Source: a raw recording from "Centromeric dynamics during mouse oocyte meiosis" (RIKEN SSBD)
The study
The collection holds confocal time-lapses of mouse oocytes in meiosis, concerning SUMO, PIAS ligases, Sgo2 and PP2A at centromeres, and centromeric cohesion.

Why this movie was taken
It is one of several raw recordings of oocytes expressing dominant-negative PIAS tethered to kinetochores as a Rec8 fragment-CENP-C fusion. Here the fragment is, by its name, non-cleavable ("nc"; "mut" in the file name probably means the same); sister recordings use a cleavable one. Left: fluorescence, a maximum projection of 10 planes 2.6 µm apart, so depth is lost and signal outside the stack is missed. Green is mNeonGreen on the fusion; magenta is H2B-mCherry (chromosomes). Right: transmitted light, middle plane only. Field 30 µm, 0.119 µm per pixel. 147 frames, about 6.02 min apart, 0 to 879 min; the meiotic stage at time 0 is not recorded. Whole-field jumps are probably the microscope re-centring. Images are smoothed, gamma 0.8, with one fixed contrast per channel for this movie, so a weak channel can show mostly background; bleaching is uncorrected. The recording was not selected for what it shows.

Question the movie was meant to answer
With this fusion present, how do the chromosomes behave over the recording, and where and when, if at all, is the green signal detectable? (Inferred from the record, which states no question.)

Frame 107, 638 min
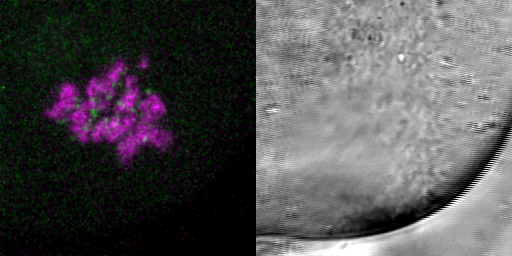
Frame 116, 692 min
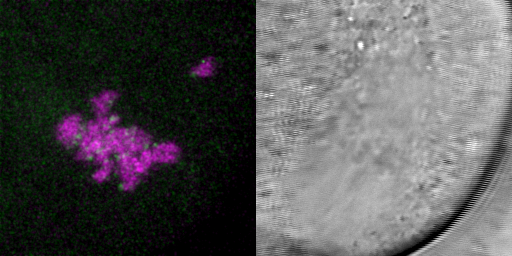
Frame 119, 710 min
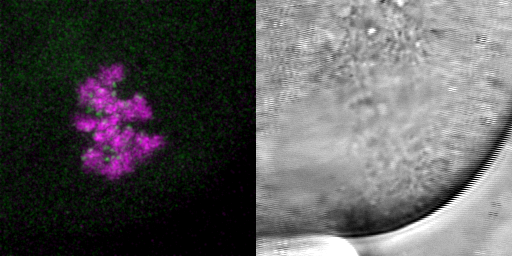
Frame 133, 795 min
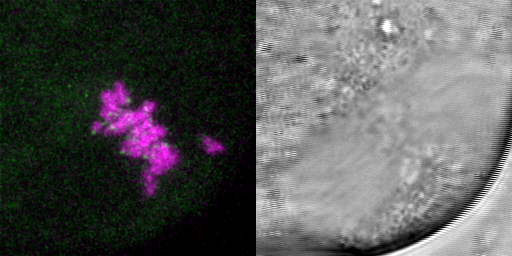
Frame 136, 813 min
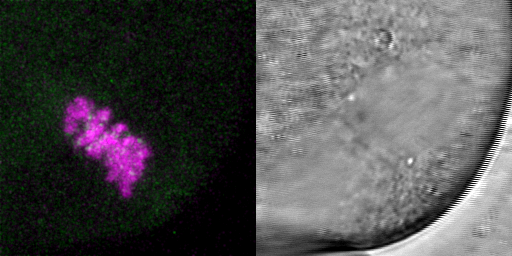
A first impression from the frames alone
Strays twice appear as two smaller bodies, which may be sister chromatids parting during arrest. Seen, from the frame-by-frame notes: at 680 min two bodies lie end to end with a fusion focus between them, and by 686 min they are about 7 µm apart. At 728 min two bodies, each with a focus, replace the single body of 722 min and together hold about its H2B. Inference: one dyad may lose centromeric cohesion away from the plate without anaphase II. That would be the expected outcome if dominant-negative PIAS weakened Sgo2-PP2A protection. Two whole chromosomes that overlapped would look the same, because mouse chromosomes vary widely in size.

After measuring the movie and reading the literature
Small stray chromosome pieces, but no split caught
In one egg cell carrying a protein built to disturb chromosome glue, small chromosome bodies wander off the meiosis II plate; they may be single sister chromatids or simply small whole chromosomes, and neither of the two apparent splits is shown to be sisters coming apart.

The tests that would settle this, a sister or centromere marker, a count of 20 dyads and a second cleavable control, could not be run. The one decisive test I could run, a stage-matched size comparison, came out against early cohesion loss in this oocyte.

What is seen. Small chromatin bodies leave the meiosis II plate. Twice a body is followed by two: end to end with a fusion focus at 680 min, then 7.4 µm apart at 686 min; and one elongated body of 1.41 dyad equivalents at 722 min, then two of 0.66 and 0.85 at 728 min. H2B is conserved in the second sequence. In the first it about doubles, so a second body arrived or defocus hid H2B. In neither of the 2 is a dyad followed into a split: strays of 0.66 and of 0.58-0.77 precede them. The maximum projection, with 2.6 µm steps, could create both sequences by overlap.

What the strays are. They measure about 0.76 here and 0.57-0.69 in the 3 other non-cleavable oocytes, against 1.40 for early loose bodies in one cleavable oocyte, L33, which has no off-plate body in 45 later readable frames. This fits single chromatids. Against it, early separate bodies in this oocyte are all dyad-sized or larger (0 of 6 below 0.95), as in L33 (1 of 12); small ones appear from frame 107. The smallest mouse dyads would give the same values, and L33's clean plate shows better congression, not intact cohesion. L18 (11 of 11 small early) and L16 (5 of 10) fit early separation better than this cell or L13 (2 of 7), although some L18 pieces are too small to be confident. The end-to-end form also occurs in early meiosis II of L33, where it is probably an intact, opened dyad. Foci do not discriminate.

I give single chromatids already loose about 45%, small whole dyads 35%, and sisters parting at these moments about 15%. Cause is untested: one control oocyte cannot link it to PIAS, Sgo2 or PP2A.

In print. The source could not be opened; PMC12436617 cites Ding et al. 2018 for SUMO/PIAS keeping pericentromeric cohesin after anaphase I. Live release of single chromatids in arrested mouse eggs is known after REC8 degradation (PMC12618256). Only loss late in arrest under this construct would be new, and it is not shown.

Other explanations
(a) Small whole dyads that fail to stay on the plate and overlap or meet (about 35%). FOR: by established mouse chromosome sizes the smallest dyads are about 0.45-0.75 of the mean, the strays' range; large early bodies may simply be dyads or touching pairs, and small ones may congress worse; frame 116 may show two foci. AGAINST: the small bias recurs in 4 of 4 non-cleavable oocytes and L33 keeps all its chromosomes on the plate late. The absence of late strays in L33 is a congression difference, and so does not itself tell chromatids from small dyads.
(b) One dyad parts into sisters at 680-686 and/or 722-728 min (about 15%). FOR: joined bodies are dyad-sized (1.22, 1.41), halves half-sized; H2B is conserved from 121 to 122; small bodies are not seen in frames 97-106, which permits a late loss. AGAINST: no parent followed; similar strays precede both; at 122 the strongest foci lie plate-facing on both bodies rather than leading opposite ways.
(c) The end-to-end form at 680 min is an intact, opened dyad. FOR: L33 shows two-lobed bodies with green between lobes (frame 90, 1.44; also 91). AGAINST: two bodies 7.4 µm apart at the next frame, though the lower one may be a different body. Remaining about 5%, including defocus artefact.

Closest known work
PMC12618256 (opened), nearest in kind: live H2B imaging of MII-arrested mouse eggs in which REC8 degradation releases and scatters single chromatids, up to four in 1.5 h, tracked in 3D. Same: single chromatids leaving dyads in MII arrest. Different: cause, and there it is measured. What would be left as new is only the trigger (kinetochore-tethered dominant-negative PIAS) with loss late in arrest, which is not shown here. PMC12436617 (opened): single chromatids in MII after deregulated separase; longer MII incubation did not significantly increase them; cites Ding 2018. PMC8629431 (opened): conversion to single chromatids after meiosis I when centromeric REC8 is removed. PMC5454377 (opened): premature sister separation in eggs of aged mice. PMC8013787 (opened): centromeric deprotection in MII; background. PMC10172491 (opened): SUMO at centromeres; nothing on this phenotype in the passages read.

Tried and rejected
Stage-matched size test within this oocyte: came out against early cohesion loss. My earlier statistic compared late strays here with early bodies in L33 (p 0.00002 to 0.003); stages differ and frames are not independent, so it is not used as evidence of significance. Foci as a chromatid test: rejected. Equality of halves (0.77 and 0.81; 0.66 and 0.85): not discriminating given the scatter of single strays (0.58-0.79). Body count: watershed gives 14-19 objects at frames 98-104, so 20 intact dyads neither shown nor excluded. Projection: could produce both 'one then two' sequences by superposition of bodies at different depths, and size changes by defocus. L35: no meiosis II.

